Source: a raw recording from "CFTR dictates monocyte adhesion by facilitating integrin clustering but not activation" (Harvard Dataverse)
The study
The authors ask what part CFTR, the channel mutated in cystic fibrosis, plays in monocyte adhesion and in the behaviour of integrins, the adhesion receptors.

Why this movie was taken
It is one of many flow-chamber recordings made on three days, with or without the chemokine CCL2 and with 0, 10 or 50 uM CFTR inhibitor, to compare monocyte behaviour under flow. This one has CCL2 and no inhibitor; no addition during the movie is recorded. The monocyte source is not recorded for this assay (human blood monocytes elsewhere in the study). The paper describes a chamber coated with P-selectin and ICAM-1. Greyscale is transmitted light with DIC-like relief; nothing is fluorescently labelled, so integrins cannot be seen. It is a single field, 512 x 512 px, about 0.97 um per pixel (inferred), with 30 raw frames 0.1 s apart, 0 to 2.9 s (rate inferred; no timestamps). Flow runs right to left (inferred). The dark band at the top appears to be a channel wall. Shear stress and time since perfusion began are unknown. 'Adherence' names the assay, not each cell's behaviour. Contrast is fixed, without registration or shading correction.

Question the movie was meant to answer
With CCL2 and no CFTR inhibitor, how do the monocytes in this field behave under flow over about 3 s: which move, which stay in place, and how fast?

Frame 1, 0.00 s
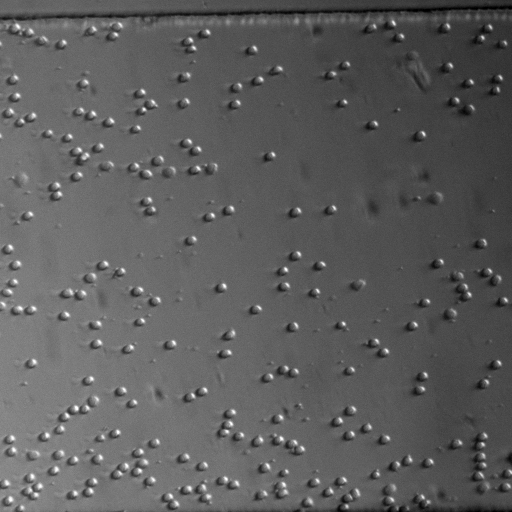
Monocytes leave the blood by a braking sequence, and this chamber rebuilds its first steps. Passing cells tether to P-selectin through PSGL-1 on their microvilli, and these bonds form and break fast enough for cells to roll. CCL2 signals through CCR2, a G-protein-coupled receptor, and in other work such signalling shifts integrins such as LFA-1 and Mac-1 toward high affinity, so they grip ICAM-1 and the cell stops. The study asks whether CFTR influences that switch; here CFTR is uninhibited, so this field serves as a CCL2-exposed reference.

The surface already holds roughly two hundred cells, so capture was well under way before recording began. Most are compact and round, about 10 to 12 µm across, with little sign of the flattening and protrusions of spreading or crawling monocytes. A few are broader and lower in contrast, perhaps starting to spread, or a different cell type or damaged cells. Cells sit singly and in pairs or short chains; captured cells may be snagging others through PSGL-1 and L-selectin, though chance crowding could look the same.

Roundness fits both rolling and recent arrest, and integrin state is invisible, so one frame cannot separate them. Displacement along the flow over the next seconds will.

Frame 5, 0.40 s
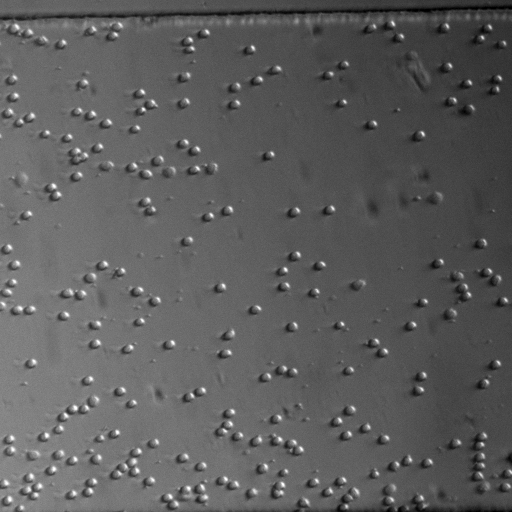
Most of these monocytes are probably rolling slowly on selectin. Over 0.4 s roughly seven in ten creep downstream, typically 0.4 to 2 µm (about 1 to 5 µm/s), while surface specks keep their places, so this is not stage drift. Several cover 3 to 4 µm (about 8 to 10 µm/s), and two near the far side from the wall cover about 10 µm (near 25 µm/s).

A free monocyte is also caught here. Near the far side it passes as a streak, moving on the order of 1 mm/s, and by 0.2 s it is a resolved cell wedged among slower ones. It then advances only about 8 µm in 0.2 s. P-selectin/PSGL-1 bonds probably tethered it, though contact with its neighbours may have helped. Its unbound speed shows that even the fastest rollers are strongly braked.

Other round cells show no clear displacement and may be held by integrin on ICAM-1, though 0.4 s cannot separate firm arrest from a pause between bond ruptures. The broader, low-contrast cells stay put, fitting spreading or stuck damaged cells. Touching neighbours often move at different speeds, so many pairs are not rigidly bound together.

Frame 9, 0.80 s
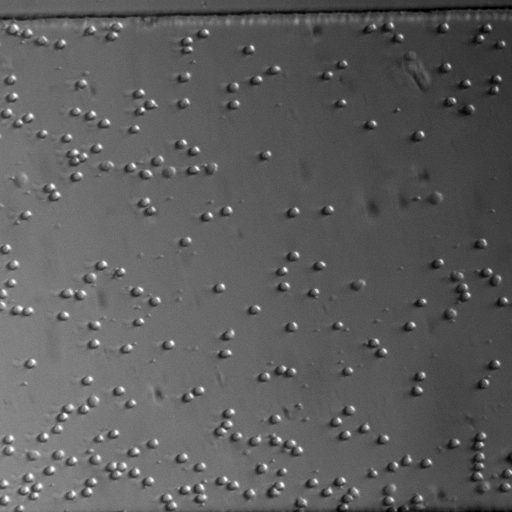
A monocyte caught moments ago now breaks free, showing that a tether here can be too weak to hold. Wedged among neighbours near the far side, it creeps on to about 0.6 s and its image fades as it reaches the next pair; by 0.7 s it is gone, leaving only a streak that runs downstream at roughly 0.6 to 0.9 mm/s. It had been held for about 0.5 s, fitting a few P-selectin/PSGL-1 bonds that broke before more could form.

A second fast cell collides with a nearly stationary neighbour and probably slides over or around it, because the cell that emerges keeps the first one's broader look. It covers about 20 µm, some 15 µm of it within a single 0.1 s, then pauses against the neighbour's downstream side, moving only 1 to 2 µm more by 0.8 s. Contact or fresh bonds therefore braked it without firmly capturing it.

Most other cells keep creeping, typically 0.4 to 1.6 µm in 0.4 s, and a few cover 3 to 4.5 µm. A minority of compact cells, commonest in mid-channel, show no measurable shift. Integrin–ICAM-1 arrest would explain them, perhaps with patchy ligand, but so would a long selectin pause.

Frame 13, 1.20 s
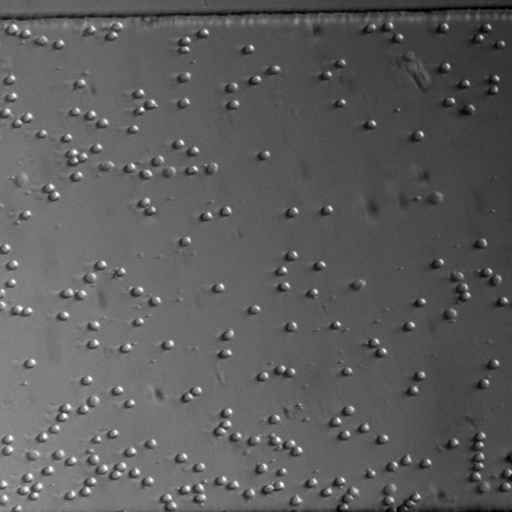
The main difference between these cells is probably how well each one is held, not how hard the fluid pushes it. Side-by-side monocytes of similar size should feel nearly the same drag, apart from local shielding, yet their speeds diverge. The cell that had passed over or around its neighbour now leaves it, covering about 9 µm downstream, mostly between 0.9 and 1.1 s, and opening a gap. Another cell covers about 4 µm (near 10 µm/s), while the cell beside it shifts far less. Differences in the number of P-selectin/PSGL-1 bonds, in patchy ligand, or in integrin engagement could all produce this.

One fast cell has now braked almost to a stop. Near the far side, a monocyte that covered about 10 µm in the first 0.4 s moves less than about 1 µm in this interval. New bonds probably took up its load, but whether integrin has locked it cannot be told from a hold this short.

Most cells still creep, typically 0.4 to 2 µm, and others, including several in the mid-channel cluster, show no measurable shift. Those are the best candidates for integrin–ICAM-1 arrest, but a long selectin pause still fits.

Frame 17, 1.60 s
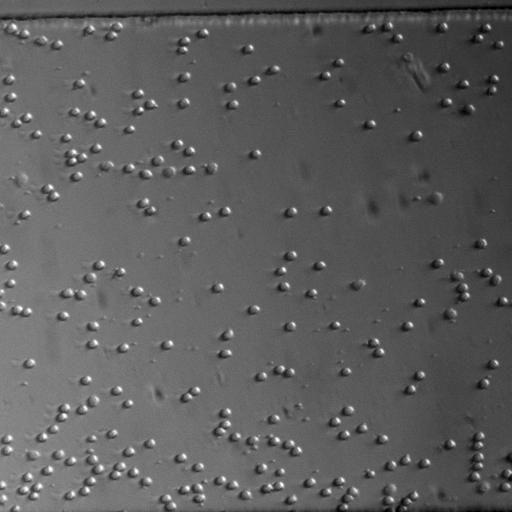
Selectin-mediated rolling probably proceeds in steps here, and one isolated monocyte, upstream of the mixed row of round and broad cells, shows it best. It travels about 8 µm downstream in 0.4 s (near 20 µm/s on average), but unevenly: early on its image smears along the flow, so it moved quickly within a single exposure, and over the last 0.1 s it advances only about 1 µm. A trailing P-selectin/PSGL-1 tether probably gave way, letting drag carry the cell forward until new bonds took the load. It has not stopped, so this looks like recapture into slower rolling and is no evidence of integrin arrest.

The cell near the far side that had almost stopped slips again, covering about 3 to 4 µm. Its hold of several tenths of a second was therefore a dwell, probably on selectin, and not lasting arrest.

A handful of others cover about 4 to 5 µm (10 to 13 µm/s), one of them pulling away from the end of its row, and most still creep, typically 0.4 to 2 µm. Several compact cells remain without measurable shift, which modestly favours firm hold by integrin on ICAM-1, though slow selectin tethering still fits.

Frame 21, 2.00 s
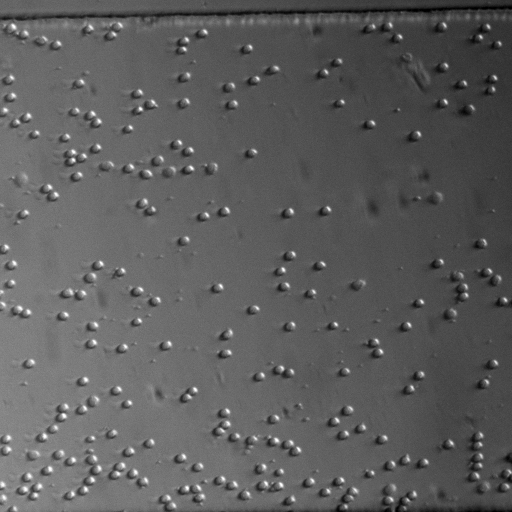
The isolated monocyte upstream of the mixed row is now braking. It covered about 8 µm in the previous 0.4 s but only about 4 µm in this one, most of it in the first 0.1–0.2 s. After that it barely advances. New P-selectin/PSGL-1 bonds probably formed faster than trailing ones broke, until together they carried the drag. CCL2-triggered integrin binding to ICAM-1 could lock such a cell in place, but a pause this short equally fits a selectin dwell, like the one that has already ended in renewed slipping near the far side.

Other cells keep moving: one just downstream of its neighbours covers about 4 µm (near 11 µm/s), and a mid-channel cell advances more evenly, about 3 µm (near 7 µm/s). Most others creep, typically 0.4 to 2 µm. Several compact cells, including some in the mid-channel groups, again show no measurable shift, so their hold has outlasted another interval.

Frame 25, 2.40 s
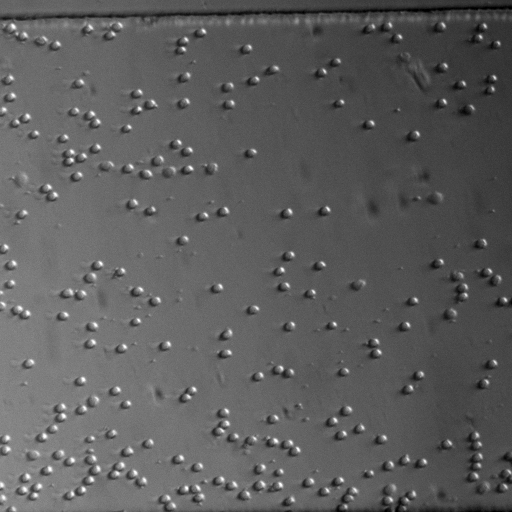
The isolated monocyte upstream of the mixed row has held after braking, moving no more than about 0.5 µm in 0.4 s. It is a candidate for passage from rolling to arrest, which integrin–ICAM-1 bonds could explain. A longer-lived cluster of P-selectin/PSGL-1 bonds would look the same.

A formerly slow monocyte shows the opposite switch. It abruptly leaves its nearly stationary partner downstream of centre-channel, covers about 8–9 µm in roughly 0.2 s, blurring within one exposure, then almost stops. One or more load-bearing tethers probably broke before others caught it; in neutrophils rolling on P-selectin, breakage of even a single tether makes the cell jump forward (PMC4928115). Another mid-channel cell moves about 6 µm downstream over 0.2–0.3 s and 2–3 µm sideways toward the wall, the sideways step within 0.1 s, perhaps swinging on an off-centre tether.

Slow movement therefore does not guarantee firm adhesion. Most other cells still creep, typically 0.4 to 2 µm, while several compact cells again show no measurable shift.

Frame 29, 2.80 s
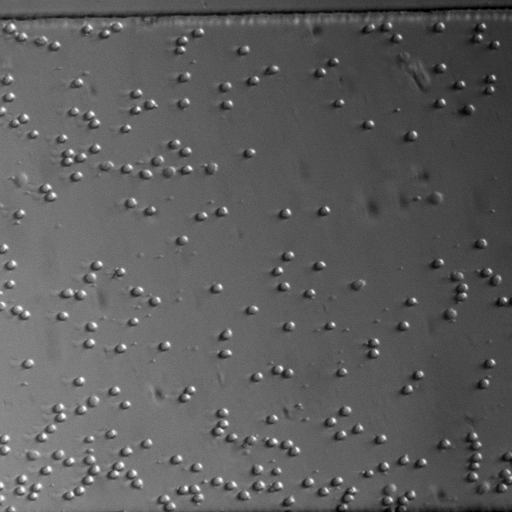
The monocytes still divide between cells that hold and cells that slip. The isolated cell upstream of the mixed row has edged forward only about 1 µm more, so its braking has lasted, but this residual creep makes very slow selectin rolling at least as likely as integrin arrest.

Near the far side of the channel, one cell in a short row creeps for about 0.2–0.3 s, blurs, then ends roughly 4–5 µm downstream, mostly within the last 0.1–0.2 s. One or more of its load-bearing P-selectin/PSGL-1 tethers probably broke. A cell beside the wall makes a similar move, about 4.5 to 5 µm, blurring early in the interval as it slips away from a neighbour that stays put. Most other cells creep, typically 0.4 to 2 µm.

In one touching mid-channel pair, a monocyte slides about 2 µm while its partner stays put, again pointing to cell-by-cell differences in hold. Several compact mid-channel cells still show no measurable shift and remain the best candidates for integrin–ICAM-1 adhesion. This field alone cannot tie that hold to CCL2 or CFTR.

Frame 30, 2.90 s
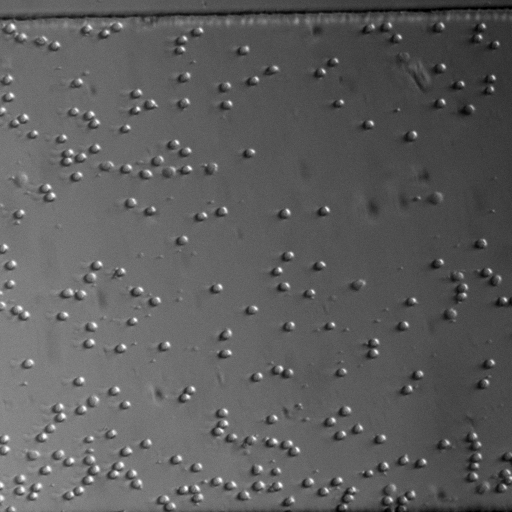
Adhesive bonds carry the drag on nearly every monocyte through this last 0.1 s, and I see no new hop, stop or clear release. Several cells edge downstream by up to about 1 µm, including one near the wall and one of the pair above the mixed row. That fits continuing selectin creep, but a step this small is close to what one frame can resolve. The isolated cell upstream of the mixed row moves no more than about 0.5 µm, so its braking still holds without settling between slow rolling and integrin arrest.

Over the whole 2.9 s the cells fall into two groups with few between. About four in five move, mostly 3 to 12 µm in all (1 to 4 µm/s on average), and about one in seven of the field slips faster than 7 µm/s for at least one 0.4 s interval. About one in five hold, mostly within half a micrometre. One cell was caught from the stream and lost again within a second. P-selectin/PSGL-1 turnover probably drives the movement, with ICAM-1-bound integrin perhaps holding the stationary cells. Testing what CCL2 or CFTR contributes requires the fields without chemokine and with inhibitor.

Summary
Monocytes on this surface are held against flow by two kinds of bond. P-selectin/PSGL-1 bonds turn over quickly and permit rolling; chemokine-activated integrin can bind ICAM-1 and arrest the cell. Neither is visible, so motion is the only readout. Roughly two hundred cells were already captured at 0 s. By 2.9 s about four in five had moved, mostly 3–12 µm downstream, whereas about one in five, commonest mid-channel, had held, mostly within 0.5 µm; few lay between. One free cell, streaking at roughly 1 mm/s, was caught near the far side by 0.2 s, crept about 15 µm among its neighbours, and was swept away after 0.6 s. Others slipped in bursts, probably when load-bearing tethers broke. One covered about 20 µm between 0.4 and 0.8 s, mostly in a single 0.1 s, passing a neighbour and then pausing against it. Another covered 10 µm in 0.4 s, almost stopped by 0.8–1.2 s, then slipped again. The isolated cell upstream of the mixed row travelled about 20 µm in all, surging before 1.6 s and braking by 2.0 s to a slow creep. At about 2.2 s a previously slow cell hopped 8–9 µm from its partner. Neither slow motion nor a brief stop guaranteed firm adhesion.

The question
The movie answers this largely for motion and only partly for mechanism. Most cells creep at about 1–4 µm/s averaged over 2.9 s, and about one in seven exceeds 7 µm/s in some 0.4 s interval, with jumps near 150 µm/s within one 0.1 s step. Some 25 compact cells, especially in the mid-channel groups, and most broad cells stay below about 0.2 µm/s throughout. Braking and renewed slipping mean single-interval speeds misclassify some cells. Speeds depend on the inferred scale and frame rate. Three seconds cannot separate integrin arrest from long selectin dwells. In two fields without CCL2 from the same day, a few compact cells also held still, so holding alone is not proof of chemokine action; one field cannot show what CCL2 or CFTR contributes.

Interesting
1. Holding cells cluster mid-channel, where nearly half hold, against about one in seven elsewhere. Patchy ligand could cause this, although some movers sit among holders. Confidence is good for the pattern in this field, low for its cause. Test by staining P-selectin and ICAM-1 on the same field after mapping speeds, and by repeating on uniform coatings.

2. Most broad, low-contrast cells never move, fitting early spreading, which increases contact and lowers drag. Damaged cells could look the same, and one faint, ring-like body drifts about 8 µm. I am confident of the association, not its cause. Test with viability dye, interference reflection imaging and integrin or ICAM-1 blockade.

3. Capture and release can both happen within a second, and hops are sudden while braking is slower. In neutrophils on P-selectin, a single tether break makes the cell jump forward (PMC4928115), which fits these hops. Confidence is high for the events, moderate for tether breakage. Test with faster imaging of labelled PSGL-1 and membrane, longer tracking, and separate selectin and integrin blockade.

